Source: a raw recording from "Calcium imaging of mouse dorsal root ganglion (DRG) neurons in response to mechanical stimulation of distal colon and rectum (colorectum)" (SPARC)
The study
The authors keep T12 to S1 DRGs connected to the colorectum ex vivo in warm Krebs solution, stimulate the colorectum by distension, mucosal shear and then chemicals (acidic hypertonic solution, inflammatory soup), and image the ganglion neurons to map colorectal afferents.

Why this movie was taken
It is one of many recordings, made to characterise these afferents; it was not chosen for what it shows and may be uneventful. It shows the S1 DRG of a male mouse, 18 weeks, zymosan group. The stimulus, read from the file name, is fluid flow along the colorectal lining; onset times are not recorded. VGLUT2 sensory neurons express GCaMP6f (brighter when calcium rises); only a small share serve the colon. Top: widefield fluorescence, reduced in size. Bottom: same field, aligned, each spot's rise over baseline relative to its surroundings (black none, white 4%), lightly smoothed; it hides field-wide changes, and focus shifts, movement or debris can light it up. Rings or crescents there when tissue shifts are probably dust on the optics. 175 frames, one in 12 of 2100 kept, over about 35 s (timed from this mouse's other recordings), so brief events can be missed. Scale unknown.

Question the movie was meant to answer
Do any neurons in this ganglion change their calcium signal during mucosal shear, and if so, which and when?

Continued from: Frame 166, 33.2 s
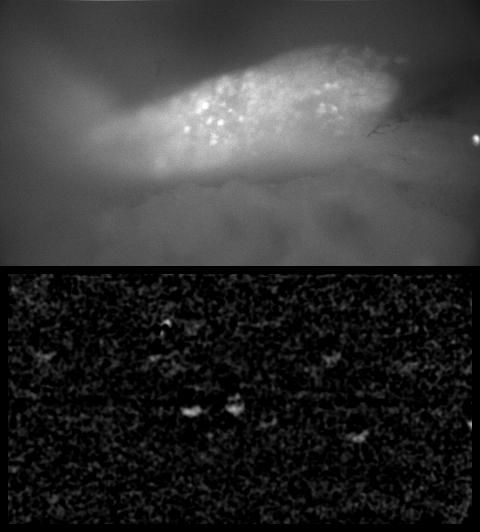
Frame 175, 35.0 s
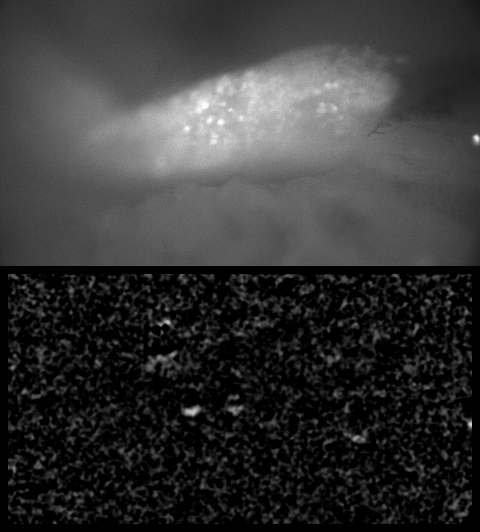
The ganglion ends the recording at its starting position, and no sensory neuron shows a convincing calcium rise. The two crescents below the central cluster hold through 34.6 s, with the blunt-end-side one at its fullest around 34.4 s. By 35.0 s that one and the crescent beyond the tapering end have weakened, those near the blunt end hold, and the upper-margin streak near the outer fibre strengthens. A small shift or refocus could do this, but noise rises across the whole map in that last frame, so even this change is uncertain. The filling near the second candidate stays joined to its dust ring and does not become a round, soma-like signal, which weakens the case for calcium entry there.

The compact spot above the capped soma, raised from about 13.5 to 17 s, stays quiet here. The lower-margin site is also quiet, although the ganglion is back in the position where that patch was bright, which supports reading the patch as calcium since cleared. No shear response is established. That does not show the afferents were silent: few neurons here serve the colon, brief or weak transients could be missed, and the flow onset is unknown.

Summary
The S1 ganglion holds sensory somata that signal through axons to the periphery and spinal cord. If flow bends or stretches a colorectal ending, spikes reaching the soma admit calcium, and GCaMP6f brightens. Here the bright somata show no sustained rise. A broad patch at the lower margin, toward the tapering end, is nearly 2% above its surroundings for the first second, then decays over about two seconds (time constant) to baseline by about 5 s, as a deep neuron clearing calcium would. A compact, soma-sized spot beside the central cluster is raised unevenly from about 13.5 s, peaks near 16.3 s at 5 to 7%, and is gone by about 17.5 s. A less certain one lasts from 19.1 to 23.5 s.

Most other change is movement. The ganglion jolts at 6.0 s, slides slowly away from about 7.4 s, is held slightly more than a bright soma's width away from about 10.7 s, and snaps back at 27.8 to 28.2 s. The patch faded while the ganglion was still, and does not reappear when it returns. In a distension recording of this same ganglion, a patch at the same place also rises and falls more than once, so I rank it at least level with the compact spot.

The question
The movie answers it only in part. No neuron shows a convincing shear response. Possible calcium changes are the lower-margin patch (0.0 to about 5 s), whose rise was missed; the compact spot above the capped soma (13.5 to 17 s); and, weakest, the spot at the lower, blunt-end edge of the cluster (19.1 to 23.5 s), which overlaps a dust ring and appears as the ganglion shifts a little further. None lies over a distinct soma that visibly brightens. Comparing 0.0 with 35.0 s best supports the patch; comparing 5.4 with 10.9 s shows crescents switching sides through movement. Responses are expected to be few: in earlier work with this preparation only 8.3% of classified colorectal afferents were in S1, and about a fifth of those were mucosal (PMC6513768). That study counted rises of 3% within 0.2 s, which neither the slow patch nor the compact spot clearly meets at this sampling. Round somata do brighten by several percent in a shear recording from another zymosan mouse's L2 ganglion, so responses of that size would show here. Without flow onset, evoked and spontaneous firing cannot be separated, and weak or brief responses may be missed.

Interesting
First, the lower-margin patch could be a deep neuron recovering from a burst; confidence is moderate to low, because it is much broader than the sharp somata and a local focus change could also fade it. Focusing there, with recording begun well before flow, would test this; a spontaneously active cell should fire again.

Second, the compact spot's roughly four-second uneven rise could mean low-rate firing in a small neuron, perhaps sensitised by zymosan. Confidence is low to moderate. All 2100 frames should show fast steps and slower decays if it is calcium. Repeated no-flow and flow trials, untreated mice, and lidocaine on the nerve, which silences spontaneous transients arising in the periphery (PMC11017743), would test drive and sensitisation.

Third, the ganglion stays displaced for roughly 17 seconds and then returns within about 0.4 s. Movement is fairly certain, but its cause is not: colonic contraction, flow pulling on the nerve, or bath perfusion could each do it. Strong contraction is less likely if the bath here contained nifedipine, as in that earlier protocol (PMC6513768). Filming the colon with a logged pump signal, and pausing flow and bath perfusion separately, would help tell them apart.

